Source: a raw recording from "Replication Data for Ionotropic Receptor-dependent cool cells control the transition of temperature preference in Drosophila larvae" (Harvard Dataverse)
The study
The authors examine dorsal organ cool cells (DOCCs), three sensory neurons on each side of the Drosophila larval head, each with a "dendrite bulb", and their possible part in temperature preference at early and late larval stages.

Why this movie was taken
It is one of 21 recordings made to compare DOCC calcium during temperature changes at 72 and 120 h after egg laying. This live larva is 120 h (late third instar), held in PBS between slide and coverslip. Ir21a-Gal4;UAS-GCaMP6m labels the DOCCs; not all need be in view. Single grey panel: GCaMP6m fluorescence (brighter = more calcium) plus background, probably cuticle/tissue autofluorescence. Each frame is a maximum projection of a confocal z-stack, lightly blurred, with fixed contrast set for this movie alone (gamma 0.7). 88 frames, 2.40 s apart, 0-209 s; 0.298 µm/pixel. Nominal protocol: about 26 °C for 0-30 s, cooling towards 14 °C at 30-60, 90-120 and 150-180 s (about frames 13-26, 38-51, 63-76), each followed by 30 s rewarming. The actual temperature trace is unknown and may be offset by seconds. No motion correction: movement and focus shifts can also change brightness.

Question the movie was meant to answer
Does DOCC fluorescence change with the temperature cycles in this larva, and if so when, where and how much?

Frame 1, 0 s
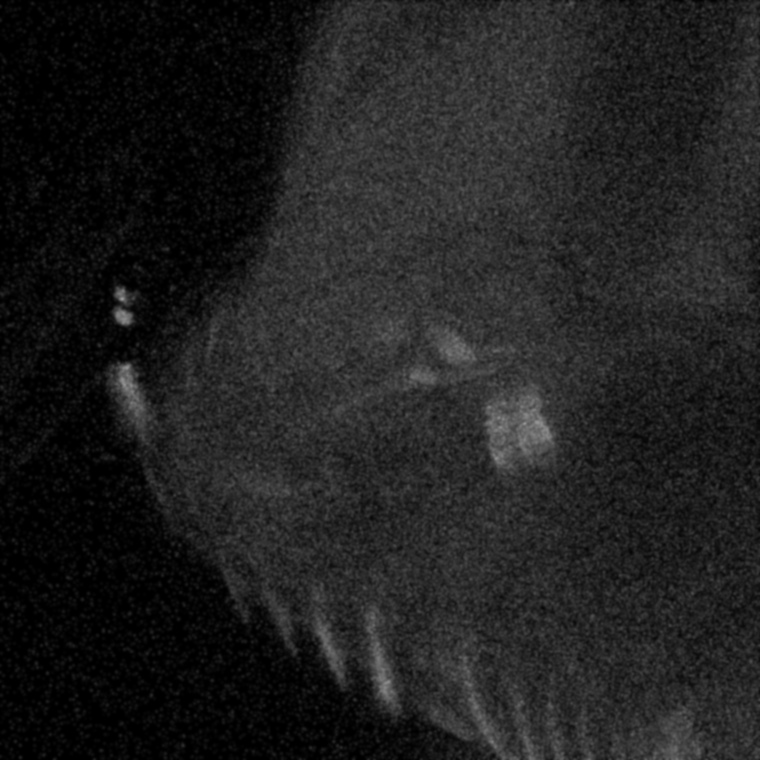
The dorsal organ cool cells (DOCCs) are thermosensory neurons of the larval head. Each sends a dendrite forward to a dendritic bulb that lies inside the larva rather than at its surface (PMC4851551), while its axon carries the signal back to the brain. Other work shows that cooling excites them through the receptors Ir21a, Ir25a and Ir93a, and that warming silences them, so they report temperature change more than absolute temperature. Cation entry and depolarisation raise calcium, which GCaMP6m reports. The three cooling steps ask whether these neurons still respond in this late third-instar larva, close to the end of feeding, when temperature preference may differ from that of younger larvae.

At nominally steady 26 °C, the neurons appear to be at low calcium. Two faint oval bodies behind the head tip are probably DOCC somata: a thin process runs forward from the smaller one, probably a dendrite, and fine strands run backward, perhaps axons. A third soma is not clear. The compartmented block behind them is brighter but has no visible process, so I leave it unidentified. The spots and streaks along the head margin are probably cuticle or mouthpart autofluorescence; the bulbs should lie deeper, at the dendrite ends. One frame gives a baseline, not a response.

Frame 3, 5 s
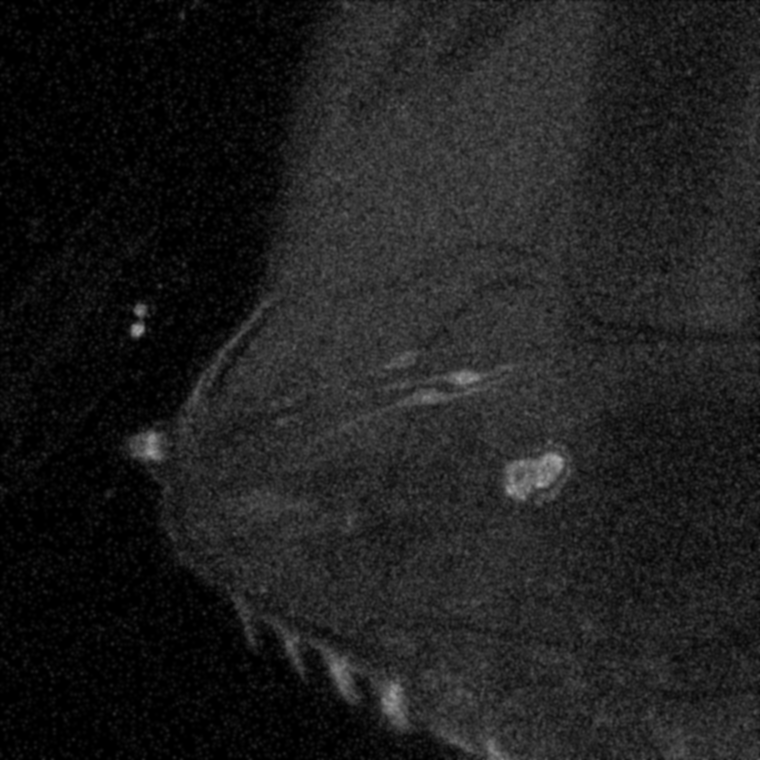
The larva shifts in its mount, and its head settles into a new pose by 2 s that it holds to 5 s. The head tip, cuticular ridges and neurons all change shape or position together, so the sharper, brighter look of the cells probably comes from movement and focus, not calcium entry. Nominal cooling is still about 25 s away, and once the head is still the cells keep similar brightness, consistent with resting DOCCs.

The new pose improves the anatomy. Two spindle-shaped bodies now taper into thin processes at both ends, as bipolar sensory neurons would, and a fainter third lies beside them. That would fit three DOCCs, correcting my earlier count of two.

The compartmented block resolves into two rounded lobes with dimmer centres. These could be labelled somata whose nuclei exclude GCaMP6m, so I should not set them aside: they are rival DOCC candidates, and cooling responses may help separate the two groups. No bulb is certain.

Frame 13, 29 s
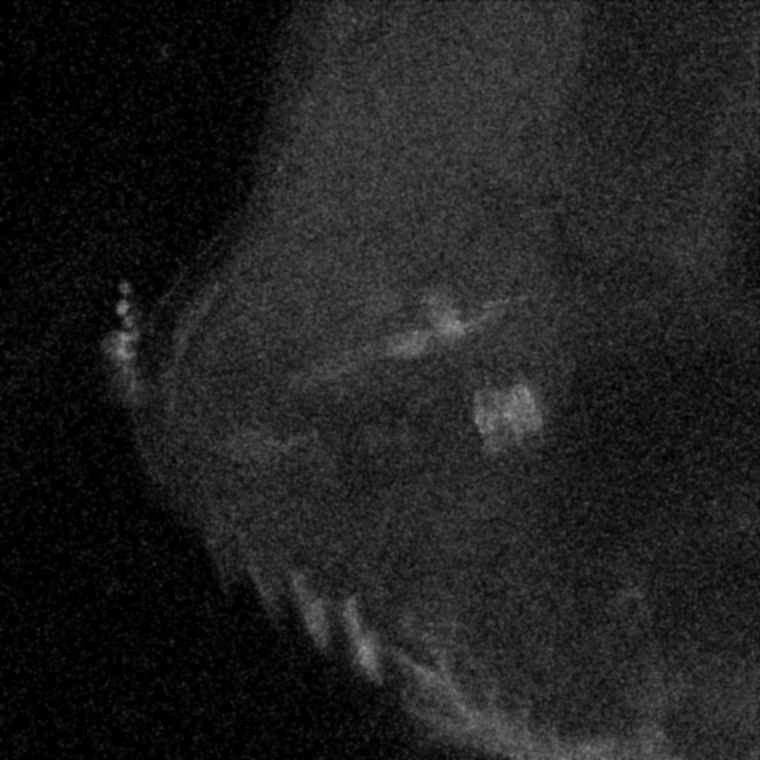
The DOCCs still look to be at rest until 24 s, while the larva's head makes two brief movements, probably muscle contractions against the coverslip. The head shifts by 10 s, is still displaced at 12 s, returns to its earlier pose by 17 s and holds it to 24 s, then moves strongly again from 26 s. Whenever it returns, the bipolar somata and their processes look much as they did at 5 s. That gives the neurons a fairly stable resting calcium level, as expected if they respond to temperature change and the nominal 26 °C is holding.

At 29 s the somata are broad and blurred, and the two-lobed structure turns square as the whole head shifts. Movement during the z-stack explains the shapes. Yet the summed signal of the soma group is about a third higher than in the earlier blurred views, so the first calcium may already be entering; cells captured twice in one stack could also add signal. The lobes return to the same shape after the first movement, so the block seen at 0 s was probably a motion effect too; their identity remains open. Cooling is nominally about to begin, so this movement blurs the true onset.

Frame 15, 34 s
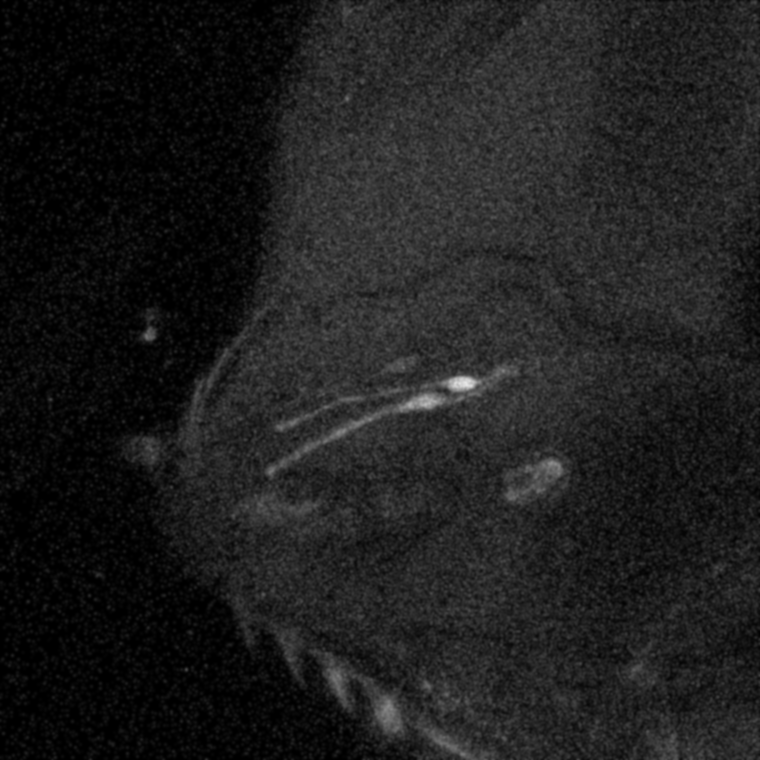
Two bipolar DOCCs are now taking in calcium as nominal cooling begins. The soma farther from the head tip is already more than twice its resting brightness at 31 s, while its partner is still blurred; by 34 s both somata and their forward dendrites stand out. The cold has probably reached the head, so the Ir receptors depolarise the dendrites and calcium rises through the cell. The staggered appearance need not mean that one of these two fires first, since movement could hide the second cell's onset.

Better focus does not explain the brightening: the somata were already sharp at 24 s, and the two-lobed structure fades to about two-thirds of its resting brightness. The lobes' fading points to a shift of focal depth, which makes the size of the rise uncertain, and weakens them as DOCC candidates. The faint third body keeps its resting brightness and shape, so it is still in view but has not responded; it may be a slower cell, or not a DOCC.

Both dendrites end in small tips well short of the head surface. That fits the internal position of DOCC bulbs (PMC4851551), although the dendrites could also simply leave the imaged depth there. Sustained brightness in a still head, then a fall on rewarming, would strengthen the case.

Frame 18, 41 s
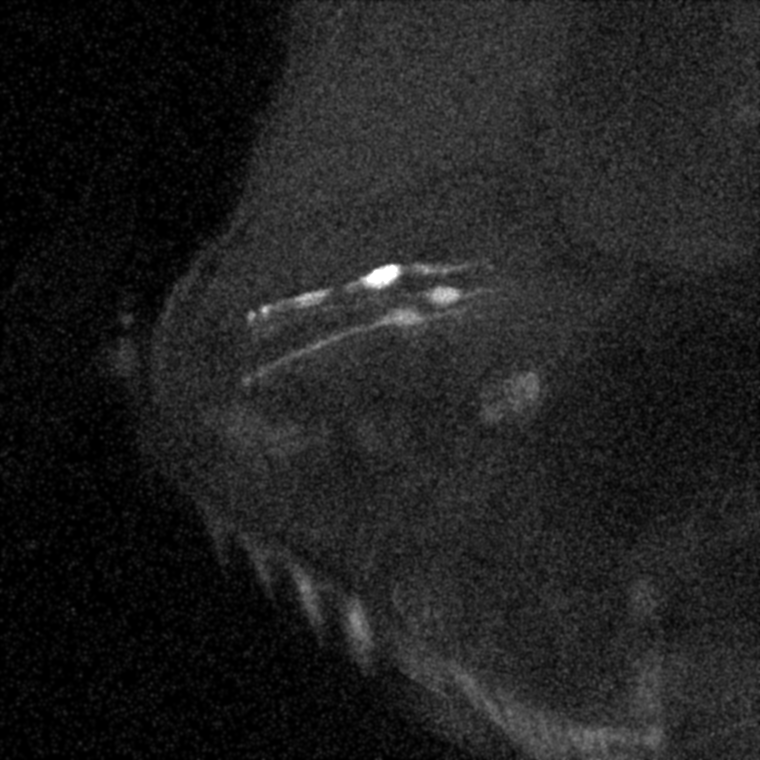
The third DOCC now joins as a bipolar neuron whose calcium rises later than its neighbours'. Between 34 and 36 s the head does not move, yet its axon lights up and its soma doubles, while the other two somata and the lobes stay nearly steady. By 38 s its soma has risen at least eightfold to the display limit and outshines both neighbours. Because it was in view at resting brightness at 31–34 s, a true delay of about 5 s explains this better than defocus. In other work one of the three DOCCs, the B type, begins to respond at about 26 °C on cooling and the two A types at about 32 °C; the B cell lies most anterior and tends to have a shorter dendrite (PMC11459462). The third cell has the foremost soma and the shortest dendrite, about 40 µm against 50–57 µm, so it is probably the B-type cell. The axon may lead the soma because calcium rises faster in a thin process, although the order of scanning through the stack could add up to one frame.

By 41 s its dendrite is bright too, with an elongated swelling partway along and small puncta at the tip, perhaps the dendrite bulb. The middle cell's dendrite fades as the head moves, so focus still affects the dendrites. The other two somata have levelled off. The lobes show no cooling-linked rise.

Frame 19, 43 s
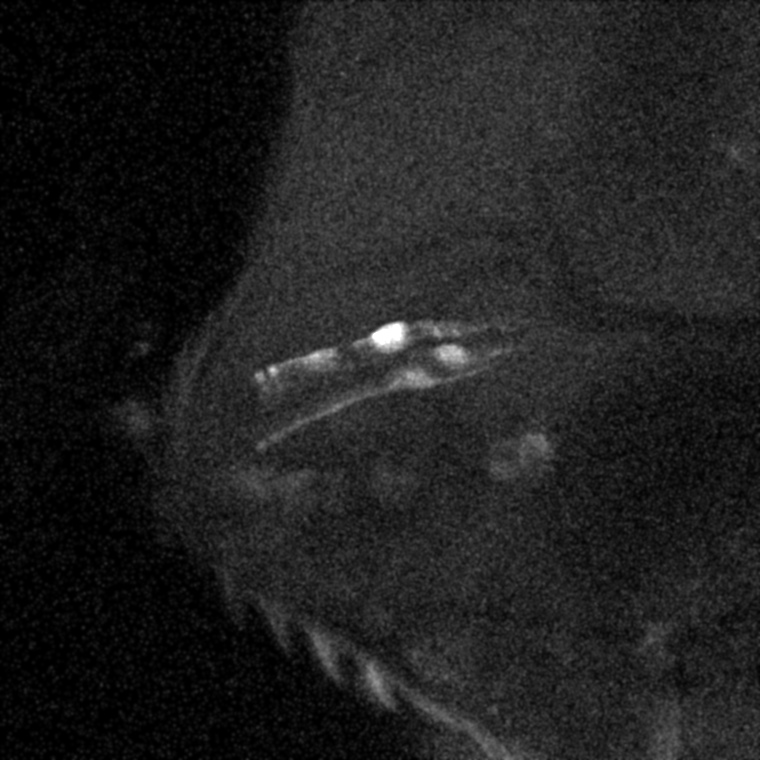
All three DOCCs hold raised fluorescence midway through nominal cooling, consistent with sustained calcium entry while the temperature is still falling. The whole head shifts by 43 s, carrying the neurons with it, yet the third cell's soma stays the brightest and its two neighbours keep roughly their 41 s levels. The dimming noted at 41 s therefore has not continued, although the slightly broader, smeared somata make small calcium changes unreadable. The third soma is also at the display limit, so any further rise there would be hidden.

The third cell's dendritic swelling and paired tip puncta move with it and keep their shape, so they are real parts of the sensory ending rather than noise. The pair could be two parts of one bulb or the endings of neighbouring dendrites. Behind the somata, the axons converge, as expected if they join a common nerve toward the brain. The two-lobed structure is dim and still shows no cooling-linked rise.

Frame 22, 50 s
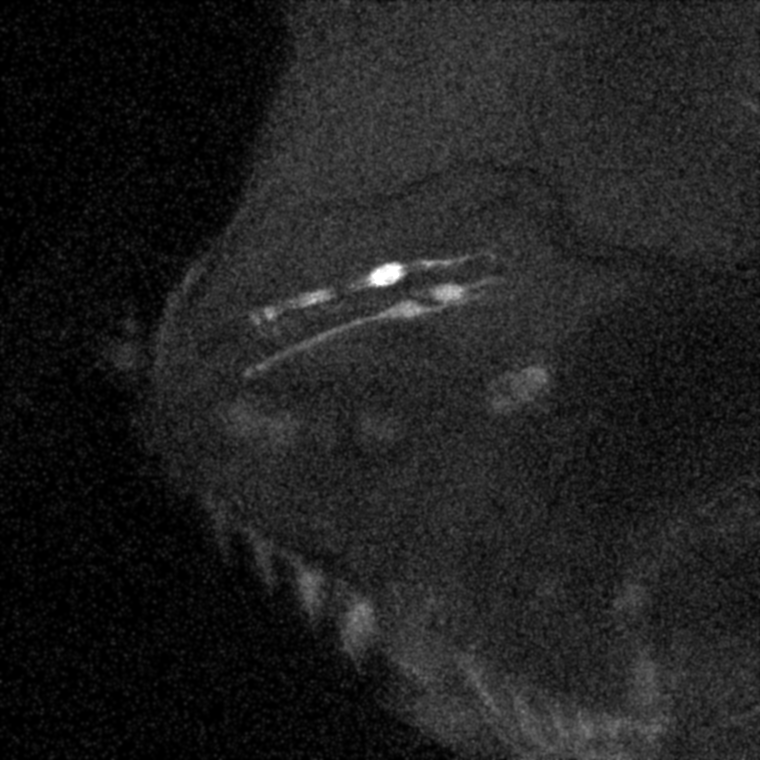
The three DOCCs probably still hold raised calcium late in nominal cooling, with no clear further rise or decay. Sustained Ir-dependent cation entry while the head keeps cooling would explain this. The third cell's soma remains the brightest, though it is too close to the display limit to show a small change.

The neuron nearest the two-lobed structure seems to weaken at 46–48 s, but its dendrite widens and blurs as it dims, then returns as a thin, sharp process by 50 s. Meanwhile the third cell's dendrite becomes crisper and then softens again. These opposite changes fit a slight roll of the head, carrying cells at different depths through focus, better than calcium leaving and re-entering one neuron.

When sharpest, the third cell's two tip puncta lie in line with its dendrite, favouring parts of one ending over two neighbouring dendrites. A fainter process beside it is probably the middle cell's dendrite. The lobes still show no comparable response.

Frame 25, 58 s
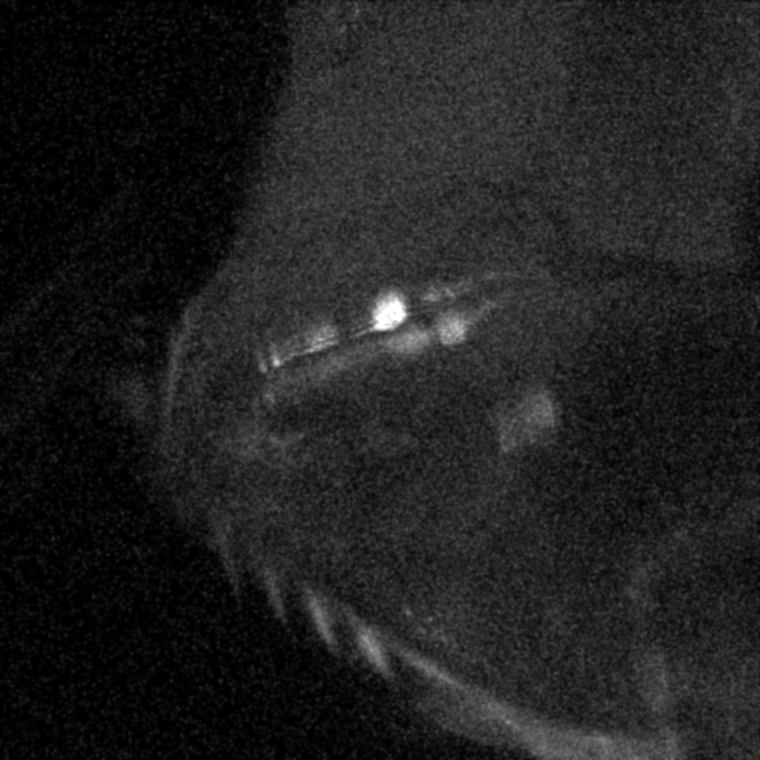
All three DOCCs probably still hold raised calcium as nominal cooling nears its end, although the head is moving too much to show whether the response is growing or adapting. The third cell keeps the brightest soma. At 55 s, when it is sharpest, its dendrite is bright along the swelling and both tip puncta, supporting the view that they belong to one sensory ending. The middle cell's soma is also crisp then.

The neuron nearest the lobes does the opposite: by 55 s its soma is diffuse and its dendrite a faint, broad band, and the dendrite stays that way at 58 s. Loss of focus explains this better than selective calcium loss, because the blurred soma spreads without losing total signal, which stays within about a tenth of its 50 s value. Early adaptation in this neuron is therefore unlikely up to 58 s. The somata look swollen at 53 and 58 s because they move during the z-stack. The lobes smear likewise, with no clear rise.

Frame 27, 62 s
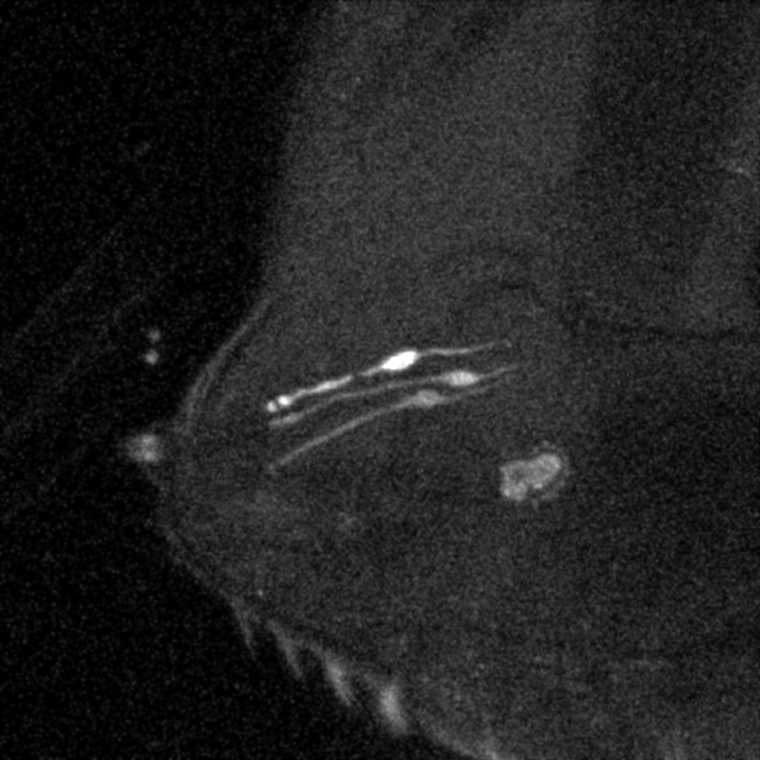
All three DOCCs still carry visible GCaMP6m signal at the nominal switch to rewarming, so calcium has not yet collapsed. That is plausible if the head warms with a lag, or if calcium clearance and the sensor trail the end of receptor current. After a further shift at 60 s, the head gives an unusually clear view at 62 s: the somata become narrow spindles again, so their swelling at 58 s was blur.

The third cell stays brightest, and its saturated soma could hide an early fall. The neuron nearest the lobes regains a sharp dendrite, supporting defocus as the cause of its diffuse look, yet it remains the dimmest of the three. It may hold less calcium or less GCaMP6m, or be declining first.

Three separate dendrites now show that both bright puncta lie on the third cell's ending; the middle dendrite has its own small terminal swelling, perhaps its bulb. The lobes sharpen into bright rims as focus returns, which is not evidence of a thermal response.

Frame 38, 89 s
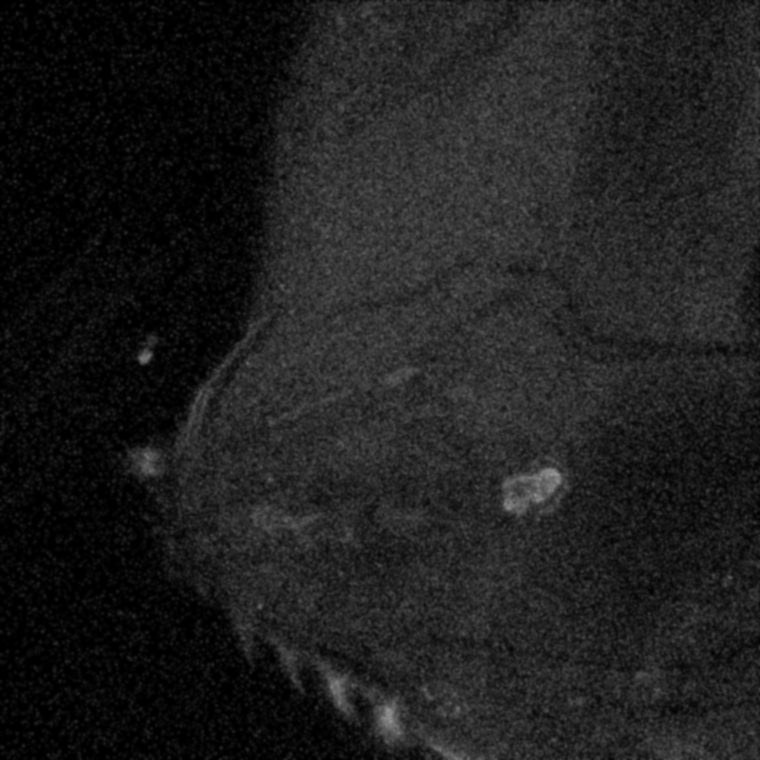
All three DOCCs now lose most of their calcium signal as nominal rewarming proceeds, the clearest evidence so far for a thermal response. Warming probably closes the Ir-dependent channels, so the neurons repolarise while pumps and exchangers clear calcium. The fall begins about 5 s after the nominal switch: by 67 s the neuron nearest the lobes has lost more than half of its soma signal and the middle cell about a quarter, while the third cell is still at the display limit. The steepest overall fall comes by 72 s, when the axons disappear and the third soma leaves saturation; a slower decline follows to 89 s. Up to 87 s the head stays nearly still and the two lobes keep their shape and brightness, so defocus cannot explain the loss.

The neuron nearest the lobes falls first in proportion to its own start, not only because it was dimmer, so the cells do not switch off together. In the third cell, the dendrite and tip puncta outshine the soma from 72 s into the low 80s, perhaps because calcium entry ends later there or local clearance differs. By 87 s both neighbours sit well below their brightness at the start of the recording, at similar focus, as expected if warming silences them below rest. By 89 s only the third soma and a trace of dendrite remain clear. Recovery during the next cooling would argue against bleaching.

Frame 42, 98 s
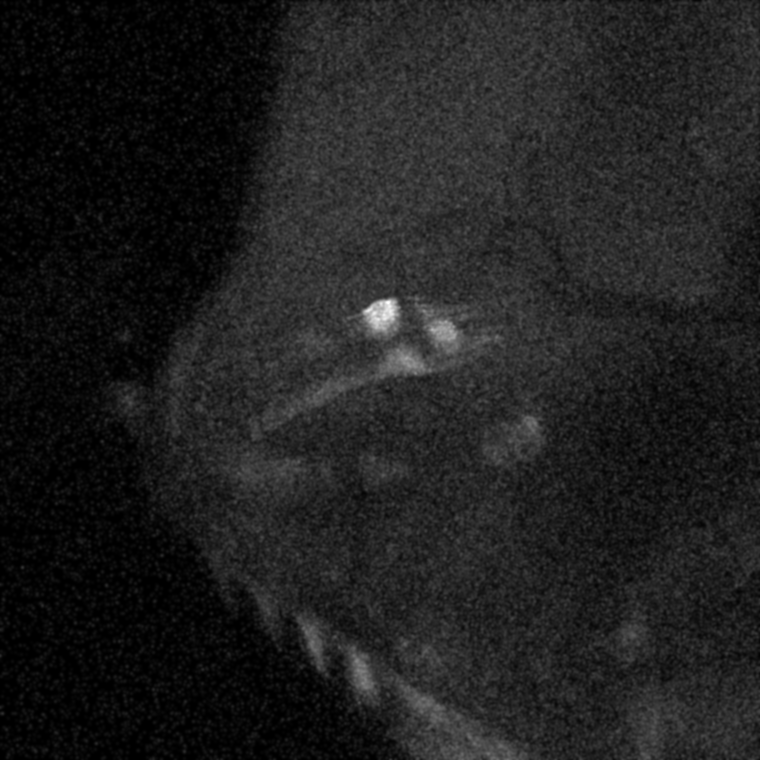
All three DOCCs light up again soon after the nominal start of the second cooling, so the fall during rewarming was mostly reversible calcium loss rather than bleaching. Renewed cooling probably reopens the Ir-dependent channels and depolarises the neurons. At 91 s they are dimmer than at the start of the recording, and at 94 s head movement leaves only blurred strands. By 96 s the two neighbours have bright somata and visible dendrites, and by 98 s the third cell is brightest again.

The third cell lagged its neighbours in the first cycle too, when its soma stayed in view and the head was still, so a truly later onset is now the simpler explanation. Here the lag is about one frame, and the moving head makes it less certain. At 94–96 s the third cell's axon is already faintly lit while its soma remains dark, repeating the axon-first order of the first cycle. The broad soma and dendrite nearest the lobes at 98 s reflect movement.

The two-lobed structure dims and blurs while the DOCCs brighten. This shows that focus has changed, so the response size is uncertain, but it gives no sign that the lobes are excited by cooling.

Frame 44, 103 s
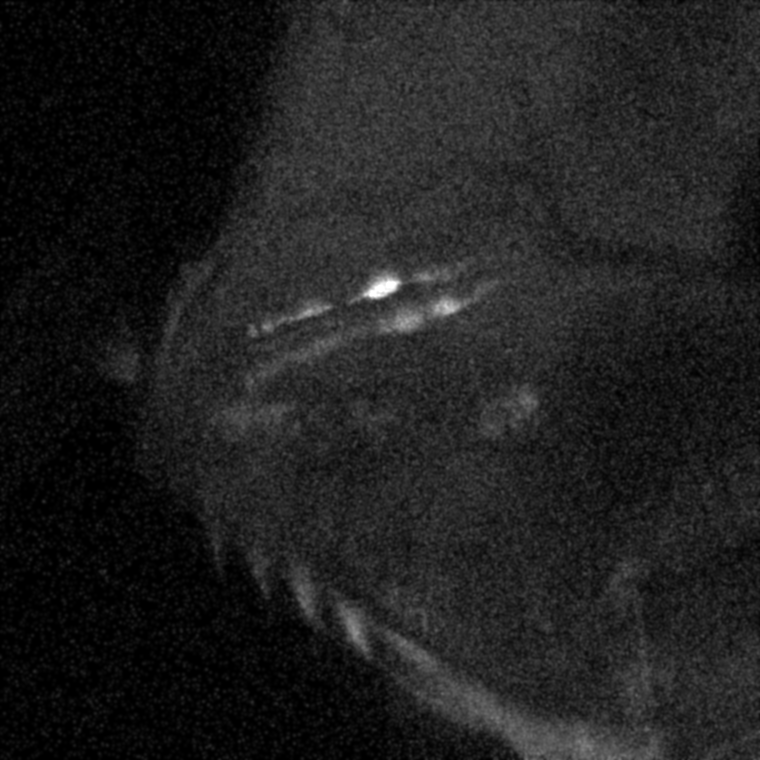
All three DOCCs now carry raised calcium early in the second nominal cooling, with the third cell strongest, as in the first cycle. This repeat strengthens the link to temperature and shows that one round of cooling and warming has not obviously exhausted the response. By 101 s the broad somata of 98 s have become narrow spindles, and the third cell's dendritic swelling, two tip puncta and axon are all bright. Calcium is therefore probably raised from sensory ending to axon, though these frames cannot show where it rose first.

The third soma is at the display limit, so response size cannot be compared between cycles. The break in its dendrite just ahead of the soma is probably a stretch outside the imaged planes, or movement between slices, rather than a calcium-free zone. At 103 s the dendrite nearest the lobes broadens and dims as the head shifts, while its soma stays visible, so this is probably defocus rather than early adaptation. The lobes remain dim.

